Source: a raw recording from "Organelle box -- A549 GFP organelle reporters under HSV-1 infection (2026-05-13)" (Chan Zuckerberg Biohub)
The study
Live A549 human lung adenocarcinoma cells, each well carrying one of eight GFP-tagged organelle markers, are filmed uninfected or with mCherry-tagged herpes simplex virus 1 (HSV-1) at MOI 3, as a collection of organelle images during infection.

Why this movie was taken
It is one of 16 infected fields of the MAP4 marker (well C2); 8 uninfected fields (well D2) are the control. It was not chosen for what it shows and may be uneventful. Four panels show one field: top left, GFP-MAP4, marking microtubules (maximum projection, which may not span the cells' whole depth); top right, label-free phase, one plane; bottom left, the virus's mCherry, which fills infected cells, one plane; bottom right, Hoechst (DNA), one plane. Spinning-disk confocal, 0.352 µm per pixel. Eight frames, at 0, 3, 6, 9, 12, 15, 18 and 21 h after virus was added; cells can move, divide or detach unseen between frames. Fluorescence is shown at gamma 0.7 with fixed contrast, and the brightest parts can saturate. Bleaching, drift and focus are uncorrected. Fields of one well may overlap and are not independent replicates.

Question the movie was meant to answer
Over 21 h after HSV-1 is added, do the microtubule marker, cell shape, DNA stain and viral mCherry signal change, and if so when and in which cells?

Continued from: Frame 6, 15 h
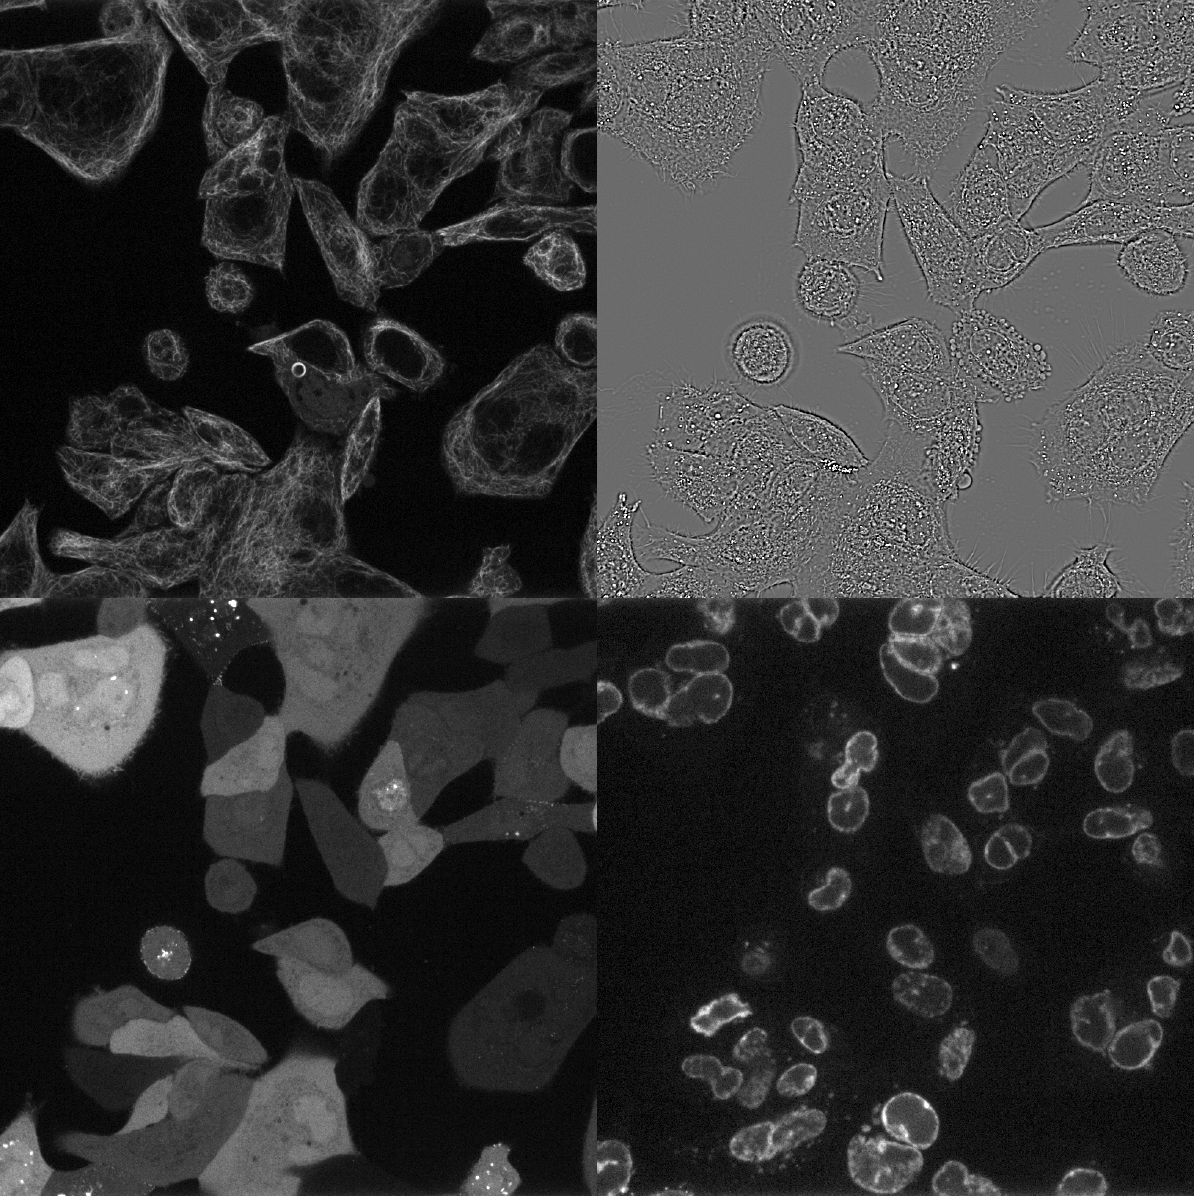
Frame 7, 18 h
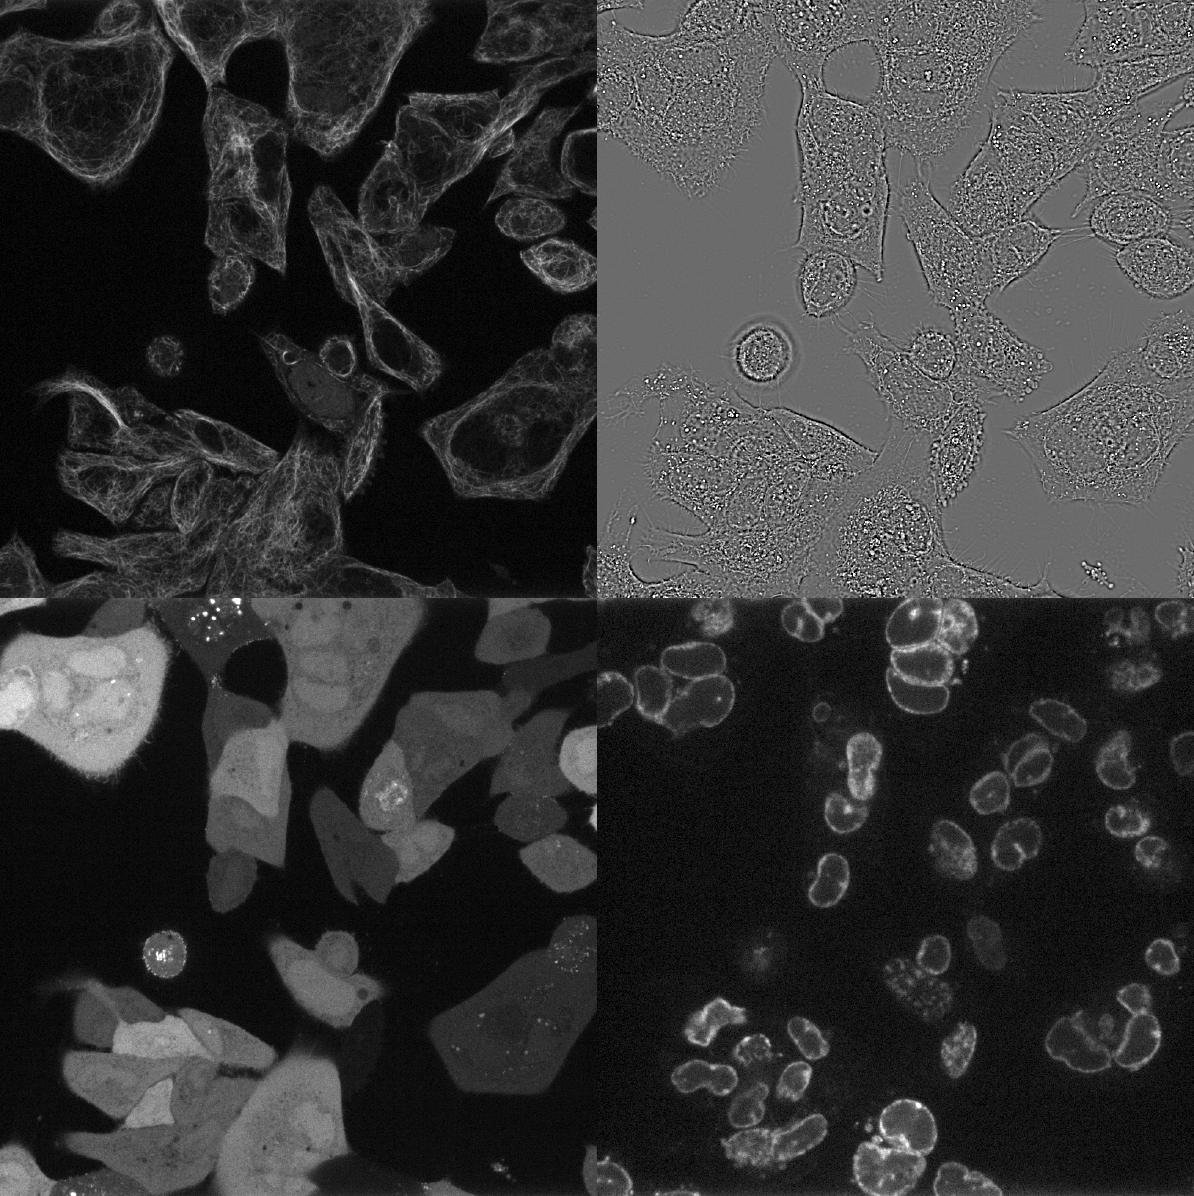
HSV-1-infected cells are now diverging: some are collapsing or dying while others stay spread with intact filaments. In the lower cell of the central pair, MAP4 stays diffuse in nucleus and cytoplasm, and Hoechst has gone from a bounded nucleus to scattered specks. Chromatin disorganisation thus comes after microtubule loss and nuclear entry of MAP4, as a damaged nuclear envelope would allow; in Vero cells HSV-1 impairs nuclear pores and envelope [PMC6584977]. Retained mCherry argues against gross lysis. The rectangular cell also has diffuse MAP4 inside its nuclei, yet they keep Hoechst rims, so chromatin need not scatter at once.

The pair's upper cell has shrunk into a small sphere with a MAP4 ring. At the lower-right edge, the shrunken infected cell is gone except for debris, so it died or detached. The strand-like right-hand cell has pulled in to an oval, leaving thin fibres.

The large right-hand cell, a late mCherry positive, has lost much of its interior MAP4 and keeps a margin band around its large, rimmed nuclei. The lower-central cell still has dense filaments, and filaments are returning inside the upper-left cell.

The mCherry-dark MAP4-ringed cell has elongated and its ring has opened, so the ring was reversible, although blebs persist along its edge.

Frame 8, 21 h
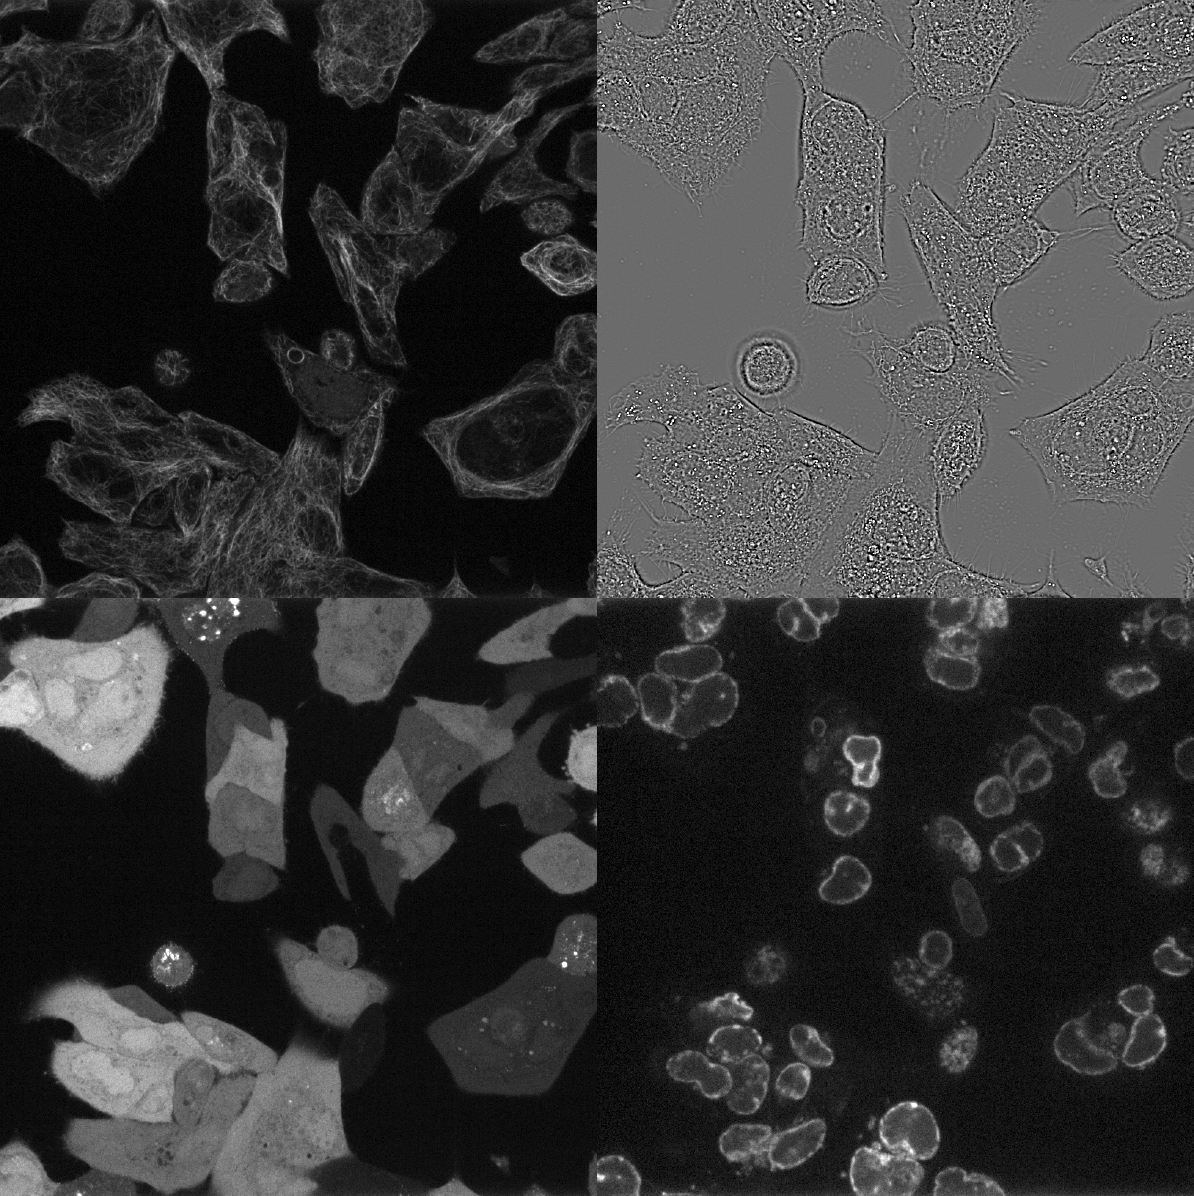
HSV-1 is probably still fusing cells while other nuclei break down. In the lower-left island, three compartments with distinct mCherry levels at 18 h now share one nearly uniform level, around at least three nuclei. Viral glycoproteins could have joined them, as probably happened in the upper-left, upper and right-hand cells. MAP4 still outlines the smallest one, so fusion would be recent; overlap remains possible, since no membrane marker is shown.

Two compact cells near the right edge now have clumped Hoechst instead of bounded, rimmed nuclei. The lower one keeps bright MAP4 filaments, so nuclear disorganisation does not require microtubule failure. The lower cell of the central pair is unchanged.

The large upper cell has retracted from its neighbours, leaving fibres, yet keeps its network. The detached sphere's MAP4 has gathered into a small radial cluster. Filaments cross the upper-left cell more evenly, with interior MAP4 now about half the margin level against a fifth at 15 h, so its thinning was partly reversible. The mCherry-dark cell, its nucleus still even and its blebs now gone, has migrated between the arms of a dim positive one.

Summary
HSV-1 uses the host nucleus to express and replicate its genome, and microtubules are its transport tracks and part of the scaffold for cell shape. At 0 h, GFP-MAP4 filaments filled A549 cells and nuclei had textured chromatin. mCherry was clear in two cells at 6 h, about a dozen more at 9 h, and most cells by 12 h. Hoechst-rimmed, cleared nuclei appeared from 6 h and made up about half by 12 h, probably because replication compartments displaced chromatin. Retraction was already widespread at 6 h, mostly in mCherry-dark cells. From 9 h, some infected cells lost interior MAP4 and kept a margin band, but others stayed filament-filled to 21 h. One cell lost MAP4 filaments at 12 h, nuclear exclusion of MAP4 at 15 h and its bounded nucleus by 18 h; a second reached nuclear MAP4 at 15 h but kept rimmed nuclei. Large multinucleate compartments appeared at 6, 9, 12 and 21 h, probably by cell fusion. Several cells rounded, one died or detached by 18 h, and chromatin clumped in two more by 21 h. Some MAP4 thinning partly reversed.

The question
Largely answered: all four readouts changed. mCherry rose cell by cell from 6 h, and nuclei changed from textured to rimmed between 6 and 12 h. Rims were found in at most 3% of nuclei in three uninfected fields. MAP4 rearranged in some infected cells from 9 h and became diffuse in two; neither change followed mCherry level, since the bright lower-central cell kept its filaments. Cell shape changed most between 3 and 9 h, before reporter was visible in many cells. Uninfected fields instead spread from about 60% to about 90% cover, gained more than half again as many nuclei and kept their MAP4 signal, while three infected fields retracted, gained none and lost more than half of it. Virus or inoculum exposure is therefore the likely cause, not imaging or bleaching alone, though each condition is a single well. Gaps of 3 h make identities and order uncertain.

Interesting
1. In the lower cell of the central pair, MAP4 left its filaments at 12 h, entered the nucleus at 15 h, and chromatin broke into specks at 18 h while the cell stayed spread and mCherry-positive. ICP0-driven microtubule loss followed by nuclear envelope damage could explain this; so could aberrant mitotic entry. The sequence is fairly clear, the cause is not. Lamin and tubulin markers, phospho-histone H3 and 10-min imaging would test it.

2. The MAP4-ringed cell stayed mCherry-dark with an even, dim Hoechst nucleus to 21 h while it lost its blebs and moved. It may have escaped entry or silenced the genome. Its dark state is clear, its tracking moderately so. Staining for ICP4 and viral DNA would distinguish these.

3. Cells probably fused repeatedly: the upper-left compartment by 6 h, the upper by 9 h, the right-hand by 12 h and the lower-left by 21 h. Evened mCherry around several nuclei and merged MAP4 outlines support this moderately; existing multinucleate cells and overlap are alternatives. Extensive fusion is typical of syncytial variants, such as those with altered glycoprotein B [PMC10892784], and this virus's fusion phenotype is not stated. A membrane dye, mixed cytoplasmic labels or blocking glycoprotein B would test it.

